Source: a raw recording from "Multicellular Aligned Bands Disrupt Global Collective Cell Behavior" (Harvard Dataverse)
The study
The authors confine primary pig aortic valve interstitial cells to circular collagen islands, microcontact-printed on soft polyacrylamide gels (about 20 kPa), and examine how the cells behave as a group. Other experiments in the collection include calcium depletion and measurements of proliferation and traction force.

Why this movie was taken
It is one of many untreated islands imaged about daily in standard medium (DMEM, 10% FBS). The cell type is inferred from the paper, as files are unlabelled. The island is nominally 400 µm across. Grey is 10x phase contrast, about 1 µm per pixel (inferred); there is no fluorescent marker, and a caspase dye added before imaging is not shown. There are three frames: culture day 1 (0.0 h, about 24 h after seeding), day 2 (27.4 h) and day 3 (50.8 h). Medium was changed every 48 h. The island was relocated and cropped each day, so position, focus and contrast vary, and single cells cannot be followed between frames. Background was evened out and one fixed contrast applied.

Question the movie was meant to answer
How are cells arranged within a circular island, and does this change over days in culture?

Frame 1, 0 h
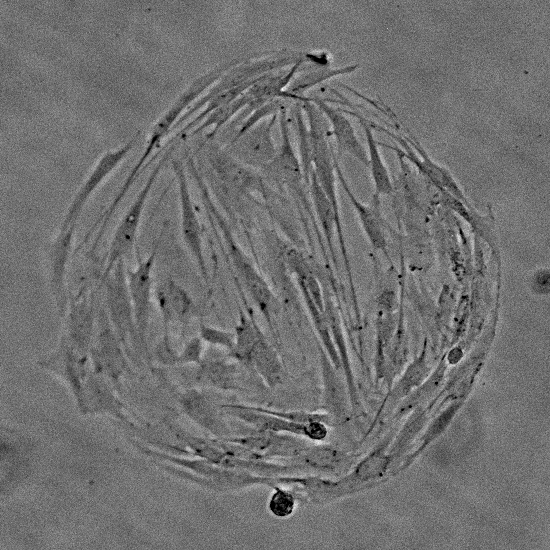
Valve interstitial cells are the fibroblast-like cells that maintain the collagen-rich matrix of the aortic valve leaflet. In culture they commonly become activated, building actin stress fibres that pull on the substrate through integrin adhesions and on neighbours through cell-cell junctions. Here integrins can grip only the printed collagen disc, because bare polyacrylamide resists attachment, so crowded spindle cells must settle their orientations within a closed boundary. The experiment asks what order they reach and whether it changes as they keep contracting, moving and possibly dividing.

By day 1 the cells have already spread, filled most of the disc and split into two orientation zones. Along the rim, thin elongated cells lie end to end, bent along the boundary, as expected where the adhesive edge blocks outward protrusion. Inside, long spindles run roughly parallel, steeply across the island, and meet the rim cells at an angle near the top and bottom. Broader, flatter cells lie between them, especially in the lower left interior, where local alignment is weaker. The circumferential order is therefore not island-wide. The few rounded, dark cells could be dying, dividing or poorly attached; a single phase image cannot distinguish these.

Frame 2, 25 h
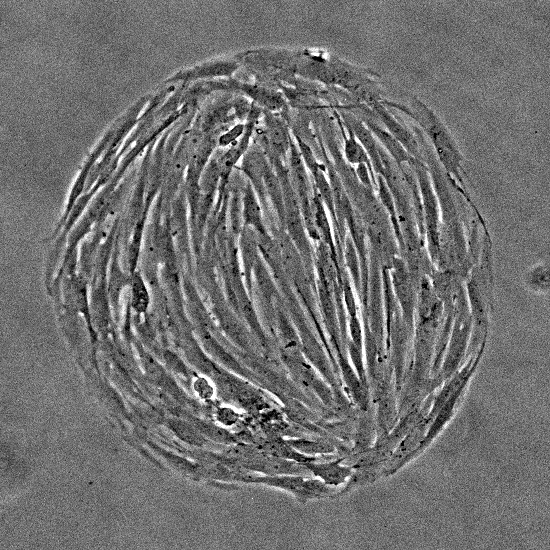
By day 2 the valve interstitial cells have become a crowded, nearly continuous sheet, and the patchy part of the interior has caught up with the rest. Narrow spindles lying side by side now replace the broad, flat cells of the lower left interior, where alignment had been weakest; the centre was already well aligned on day 1 and stays so. The spindles curve from near the top of the island to near the bottom, blending into the rim arcs at the sides and converging or arching at the two ends. Circumferential order therefore still does not extend to the centre.

Cell number has probably risen through division in serum, though single cells cannot be followed; sharper contrast may exaggerate the packing. Crowded elongated cells tend to align with neighbours, and a closed circular edge prevents perfect alignment everywhere. In other spindle-cell layers grown in a disc, the mismatch gathers into two half-turn defects (PMC8767198). This sheet has exactly two on a coarse map of orientation, one roughly 65 µm inside the top edge and one roughly 45 µm inside the bottom. Both were already near these places on day 1, so crowding has filled in an existing pattern, not built a new one.

Two rounded, bright-edged cells beside granular material in the lower left may be dying; division is possible for the rounded cells.

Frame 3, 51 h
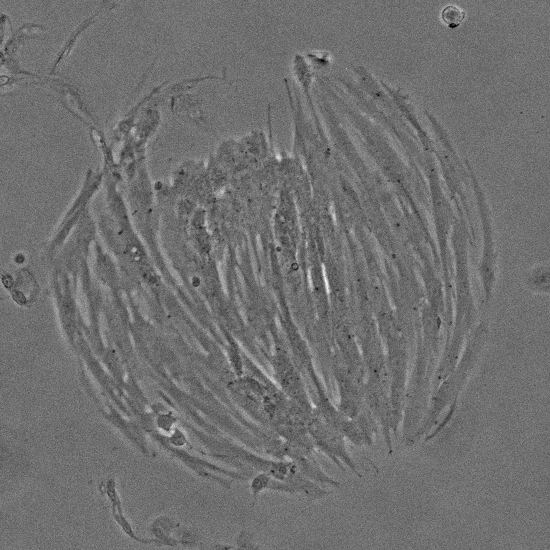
The cell sheet has failed at both ends of its long axis. By day 3 the top and upper-left interior and its rim have pulled back or been lost, leaving a bare notch about 80 µm deep, and the bottom edge has drawn in by about 25-35 µm, mostly toward the right. Together they bare roughly 7% of the area covered on day 2. Flat, granular cells border the notch with a ragged edge, and a narrow strand of cells runs from its outer flank off the island.

Side-by-side spindles contract along their length, so tension probably concentrates where they converge at the two ends. The losses fall at or beside the two day 2 orientation defects, and thin straight processes still reach from the notch edge toward the former rim, as if cell bodies retreated from tips that held. This fits detachment once contraction exceeded adhesion. Cell death could also have started it, as could shear if a medium change fell in this interval, though shear alone would not readily pick out opposite ends. The off-island cells may be peeled cells still tethered to the sheet, or cells from elsewhere.

Surviving spindles still run steeply from end to end and curve along both sides. At the lower right many now end as separate tips where rim cells had crossed their path, so circumferential order is lost at the ends and kept along the sides. Lower contrast prevents comparing cell density.

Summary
Valve interstitial cells grip the printed collagen disc through integrins and pull on it and, probably, on each other. The non-adhesive gel around them forces crowded spindles to fit their alignment inside a circle.

On day 1 (0 h), elongated cells followed most of the rim, while interior spindles ran roughly parallel across the island among broad, flat cells, already converging near the top and bottom. By day 2 (27.4 h) the cells formed a nearly continuous sheet, probably partly through division. Side-by-side spindles replaced most of the flat cells and curved from one end of the island to the other, merging with the rim along the sides.

By day 3 (50.8 h) the sheet had failed at both ends. A notch about 80 µm deep opened at the top and upper left, and the edge at the lower right drew in by about 25-35 µm, leaving separate spindle tips; together about 7% of the day 2 area was bared. Side arcs and the end-to-end axis survived. Contraction exceeding adhesion is a plausible cause, but cell death or medium-change shear could also have contributed.

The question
The cells combine rim-following arcs with a roughly parallel interior, rather than forming concentric rings throughout. The axis and the two orientation defects near its ends are present on day 1. What changes is how completely the pattern is filled and then where it breaks: frame 2 shows the patchy interior aligned and packed, and frame 3 keeps the axis but loses rim-following cells at both ends and part of the sheet.

The movie answers the question partly. The arrangement and its changes are clear in this island, but daily frames cannot show whether rotation, division, migration or cell loss produced them. Three other untreated islands suggest what is shared: all have an aligned interior inside a mostly circumferential rim by day 3. One (27-1) also lost rim cells at both ends of its axis on day 3 and was deeply notched at both by day 4, while two (4-1 and 6-2) kept an almost complete rim through day 4. Loss is therefore not inevitable.

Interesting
1. Both day 3 losses lie at or beside the two day 2 orientation defects, and island 27-1 also failed at opposite ends of its axis. Orientation defects may concentrate stress or weaken adhesion; in epithelial sheets on soft gels, defect stresses have been linked to hole formation (PMC13469578). The coincidence is fairly clear, the mechanism a guess. Map defects, traction and caspase signal hourly across many islands, with and without myosin inhibition.

2. The central axis stayed within about 11° over the three days, despite crowding and later loss. Early alignment may template later order, perhaps through aligned matrix. In the three other islands the central axis on day 1 also lay within about 10° of this one, though it wandered more later, so a shared cue from printing or the gel is possible; four islands are too few to tell. Track nuclei, image fibronectin and collagen, and rotate the stamp between dishes.

3. On day 3, strands of cells lie outside the disc near the upper and lower left. They may be peeled cells still tethered, debris that drifted in, or cells crossing on newly deposited matrix. Confidence in any one is low. Image continuously through the medium change, label live cells and stain matrix outside the print.

